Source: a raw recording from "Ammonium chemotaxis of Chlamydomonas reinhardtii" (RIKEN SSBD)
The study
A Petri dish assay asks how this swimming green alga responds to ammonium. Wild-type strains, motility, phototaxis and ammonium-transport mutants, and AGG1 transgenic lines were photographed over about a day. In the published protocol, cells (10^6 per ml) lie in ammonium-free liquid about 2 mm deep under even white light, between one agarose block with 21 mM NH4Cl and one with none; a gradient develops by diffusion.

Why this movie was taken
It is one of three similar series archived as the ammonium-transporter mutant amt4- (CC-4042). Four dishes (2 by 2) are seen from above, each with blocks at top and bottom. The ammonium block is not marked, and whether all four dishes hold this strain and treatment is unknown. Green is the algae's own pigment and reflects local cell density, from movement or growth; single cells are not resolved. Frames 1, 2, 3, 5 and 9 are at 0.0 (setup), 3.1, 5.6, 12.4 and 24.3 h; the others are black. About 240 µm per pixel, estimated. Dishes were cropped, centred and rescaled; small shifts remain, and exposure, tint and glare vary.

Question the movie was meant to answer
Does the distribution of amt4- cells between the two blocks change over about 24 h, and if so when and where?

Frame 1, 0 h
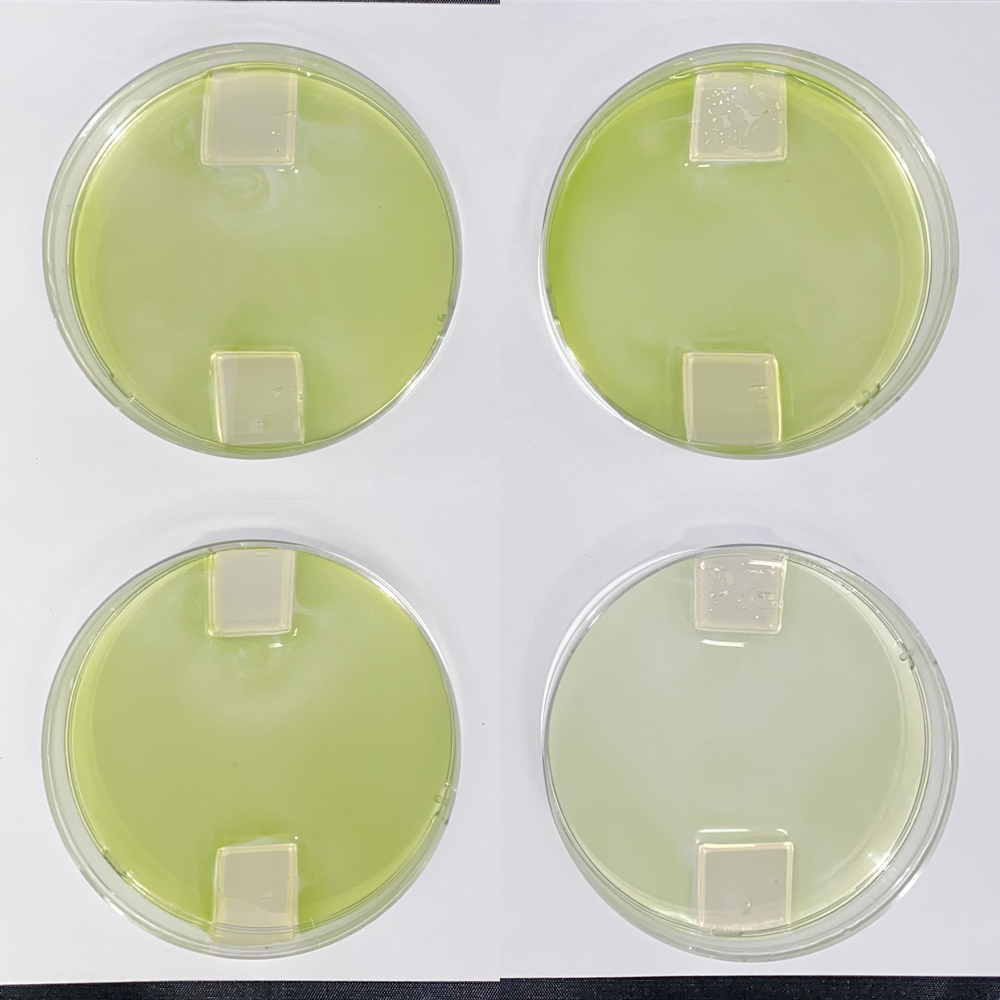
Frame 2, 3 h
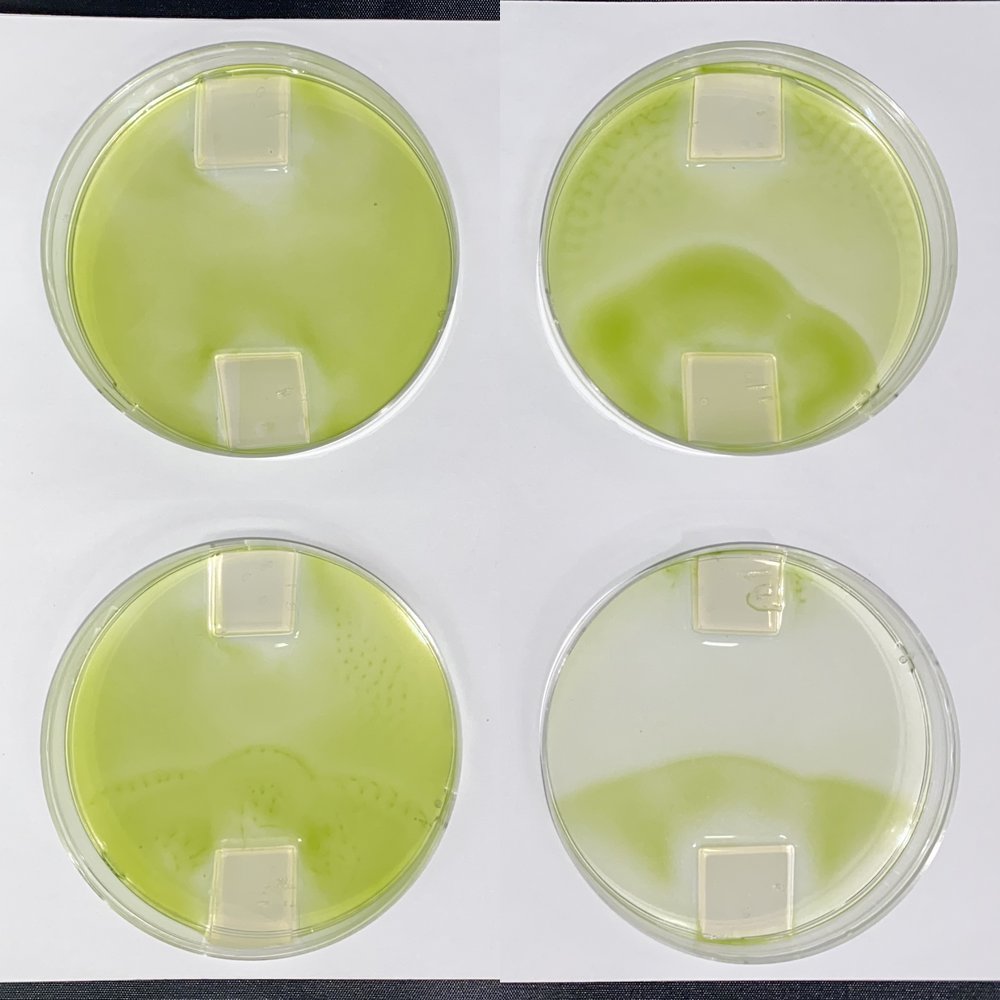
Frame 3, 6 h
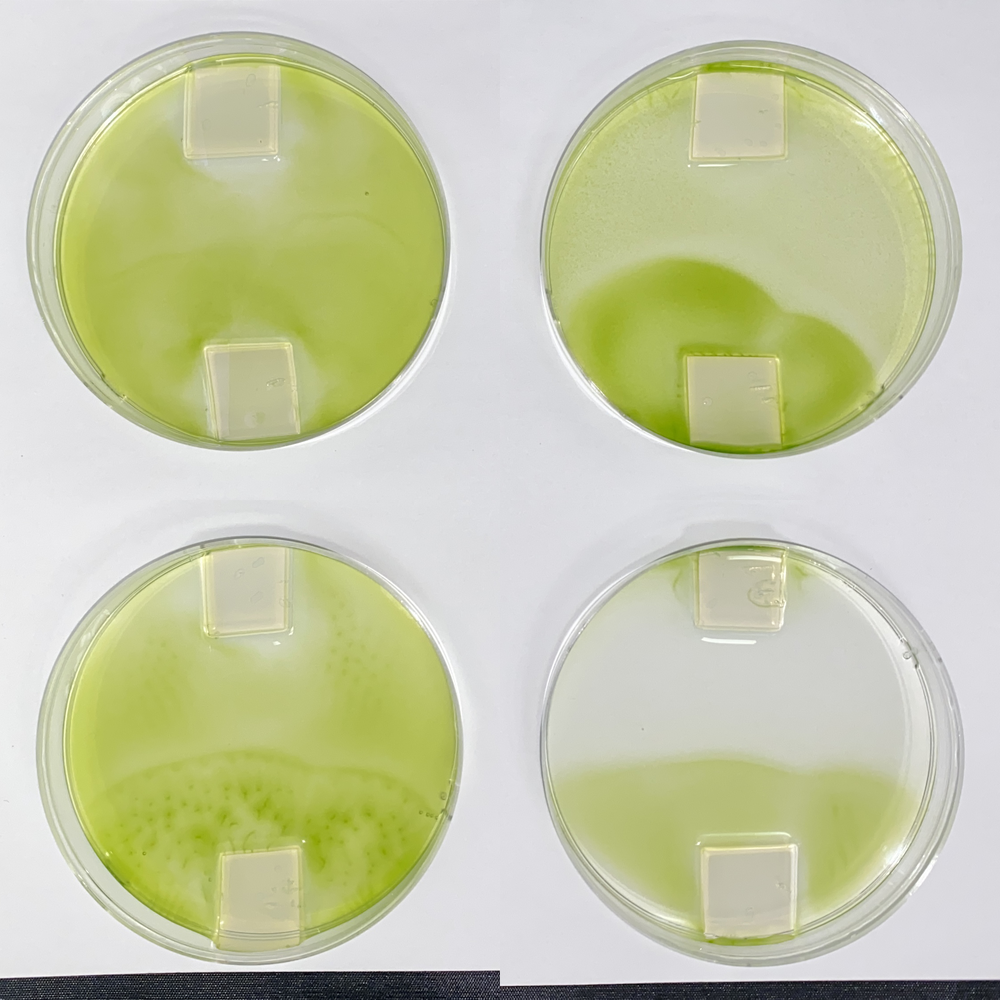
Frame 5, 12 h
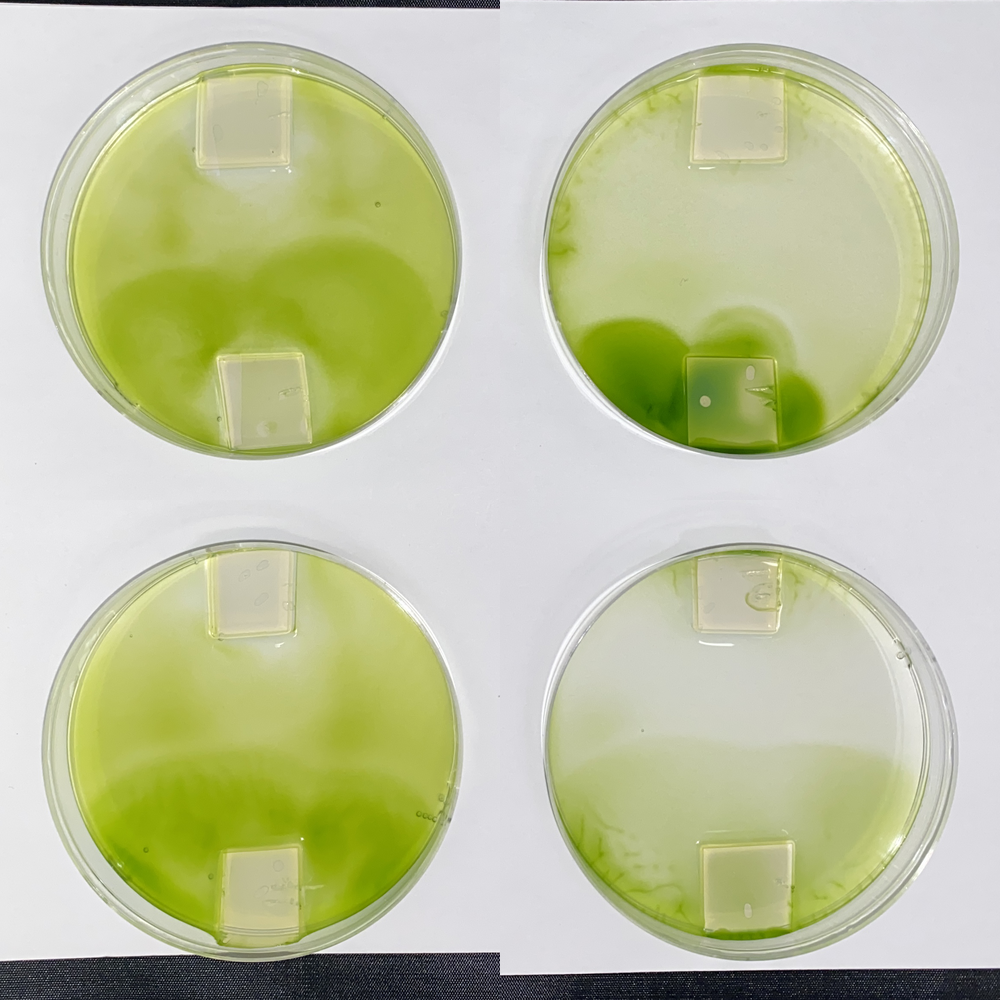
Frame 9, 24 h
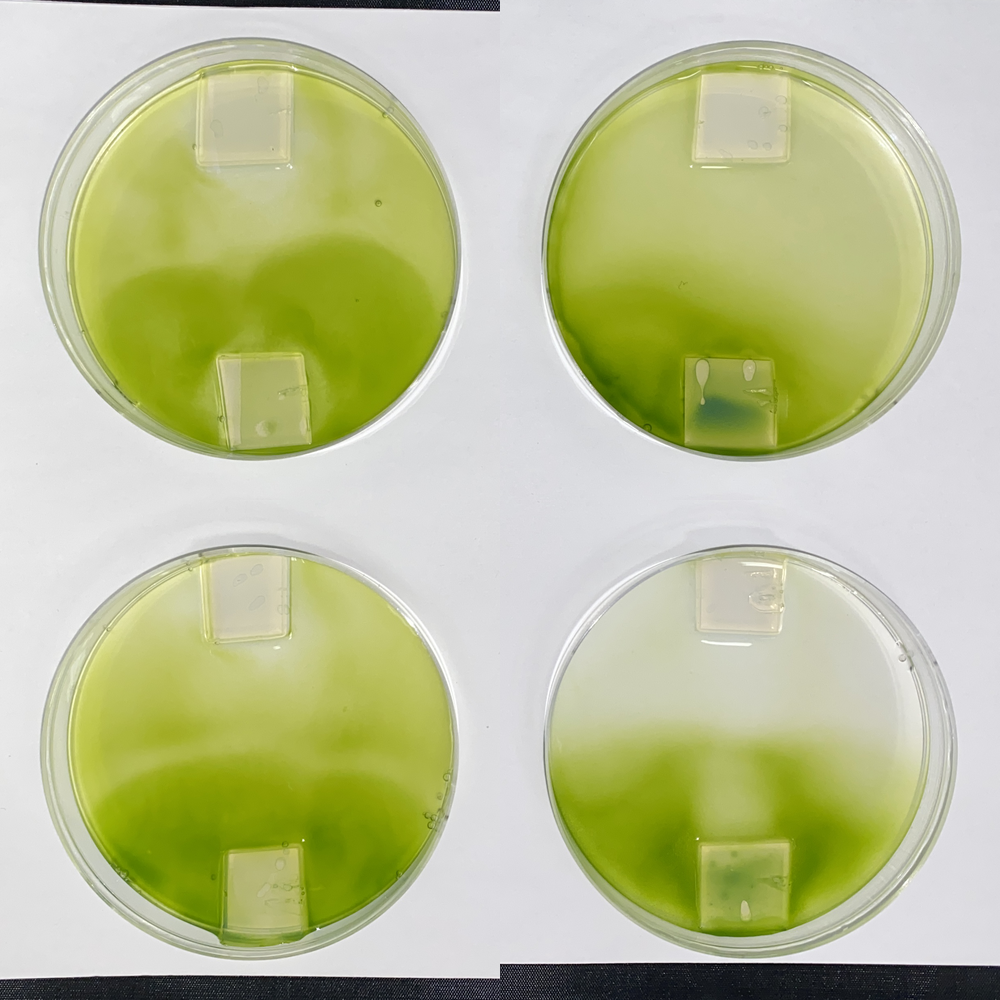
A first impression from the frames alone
The chemotactic crowd collapses onto the block by 12 h, then disperses and refills the vacated half by 24 h. Seen: the cells form a broad arch at 3 h that tightens at 6 h. By 12 h they are packed into dense lobes against the block and the far half is nearly empty. By 24 h the lobes have dissolved into a smooth slope and the far half has greened. A passively spreading attractant should widen the attractive zone, not shrink it and then release it. Inference: a dense population consumes ammonium as fast as it is supplied and so keeps the gradient short, until either the source is spent or the cells become replete and lose attraction. The far half could refill from swimmers or from division; pigment alone cannot separate these.

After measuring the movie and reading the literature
Algae crowd at a block, then loosen
In the upper-right dish of all three movies, swimming algae packed toward one agar block (presumably the ammonium block) by about 12 hours and spread out again by 24 hours, but the emptied half clearly turned green again in only one or two of those dishes.

What could not be tested comes first: ammonium was not measured, dishes are unlabelled, and no cells were counted. The movements below are seen; every cause is inferred.

In the upper-right dish, algae form a broad arch near the lower block at 3 h, pack into dense lobes by 12 h, and by 24 h form a softer, wider slope while the far half greens. Crowd area goes 10.9, 3.1, 5.9 cm2 at 5.6, 12.4 and 24.3 h; peak red density falls from 0.435 to 0.304 and edge steepness halves. Tightening then spreading holds at three thresholds in 3 of 12 dishes, the upper-right one in each of 3 movies. Far-half greening is weaker: 2 of those 3 in blue minus red, and 1 of 3 in raw red. In the 24 January dish raw far red fell, so yellowing or tint may contribute. Some dishes without collapse also gained blue, and the near half gained rather than lost pigment. Cells leaving the crowd to refill the far half is therefore not shown.

Each photo is a single colour projection through 2 mm of liquid, hours apart. Settling, exposure or rescaling could alter brightness, and small shifts could move a contour by a millimetre or so, but they would not dissolve lobes. Disturbance when lids came off cannot be excluded.

The first reader's argument is weaker than the observation. Crowd contraction needs no consumption: climbing cells keep arriving, as the source paper describes, and a crude no-uptake model also gathers them. The release is more informative. The block carries about 17 umol ammonium, which growing cells could largely use (quota is my estimate), and with molecular diffusion the model loosened only once the source was exhausted. Yet that case did not refill the far half, equally dense left dishes never released, and the faint 20 January dish loosened too. Fast mixing, suggested by the paper's tracer fit, gave slight refilling without uptake. Starved, lit cells can also lose attraction by becoming gametes. I hold depletion at about 40%.

The nearest paper opened is the source, PMC10319813. It reports the inward phase and, for CC-124, cells remaining at the source after 24 h; for CC-4042 only an index above 2 after 6 h, with Fig. S7 not viewable. It argues against AMT4 uptake. What remains is late loosening in three unlabelled dishes; eight searches found no report of it. Gradient reshaping by consumption is known elsewhere.

Deciding test: measure ammonium at 12 and 24 h, add a fresh block to released dishes, and move released cells to a fresh gradient. Renewed crowding means the gradient was lost; none means the response was lost.

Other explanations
1. Ammonium evened out by convection or mixing without uptake (about 20%). For: the paper's tracer fit gave 1.42 x 10^-4 cm2/s against a published 4.4 x 10^-6, about 30-fold faster (the authors attribute the gap to image analysis); the no-uptake model with strong mixing gave a small refill, far density 0.62 to 0.71. Against: left dishes of the same geometry do not release; the paper claims a gradient for 24 h.
2. Gradient intact but response lost (about 20%): N-starved cells in light become gametes and lose attraction. For: PMC4844308 says mature gametes are not attracted by ammonium, and wild type shows reduced chemotaxis (to nitrite) after 3 h without N at 30 umol photons/m2/s, about the light used here. Against: the crowd sat at a presumed nitrogen source and tightened until 12 h. Loss of attraction in N-replete cells is a variant with no evidence found.
3. Far-half greening from growth, yellowing or rim cells rather than the crowd (about 12% as main account of the greening). For: whole-dish red rises 15% (0.099 to 0.114), blue rises more than red, far blue-minus-red rises in dishes without collapse, and the near half gains pigment. Against: does not explain halved edge steepness and larger crowd area.
4. Exposure or glare, lid removal, bumping, settling or a light bias (about 8%). For: upper-right position in every movie; single photos; 24 Jan far red depends on the correction. Against: block-referenced blue, and a changed crowd shape that exposure cannot make.

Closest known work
Nearest: PMC10319813 (opened, source): same assay and files; inward movement is already reported. Left as new: loosening between 12 and 24 h in the upper-right dishes, at odds with 'remained near the source' stated for CC-124.
PMC11621555 (opened, passages only): later ammonium lane assay; slope index for CC-125 peaks around 6 h, which may imply a later decline; no collapse-then-refill in the passages read; cites normal chemotaxis without AMT4.
PMC4844308 (opened, passages): starvation plus light switches off chemotaxis to nitrogen sources; supports rival 2; capillary counts, no spatial pattern.
PMC4794234 (opened, passages): Dictyostelium reshape imposed gradients by degrading attractant, and inert tracers misrepresent them; the same idea as the first reader in another organism.
PMC11666058 (not opened, search opening only): bacterial uptake reshaping nutrient plumes.

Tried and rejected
Corrected from my first draft: I said half the starting red OD remained at 12 h, without subtracting dish and medium; net of an emptied dish it is about 25%. I also said that the 20 Jan right dishes do not repeat; the all-dish test shows that the upper-right one does tighten and spread, without far-half greening.
Blue OD for crowd density: saturated in lobes, replaced by red, which may still underestimate packed cells. Automatic dish detection failed in some frames (main lower-right 5.6 h; several 20 Jan frames); not used. Steepest-edge front confused by the block edge; replaced by half-height fronts. Density as sole cause: rejected by the left dishes. Shrinkage as proof of consumption: rejected by the model. Tint as the cause of apparent 20 Jan lower-right refilling: accepted. Tests that could not be run: ammonium measurement, cell counts, dish identity, Fig. S7. Eight searches found no report of this release.

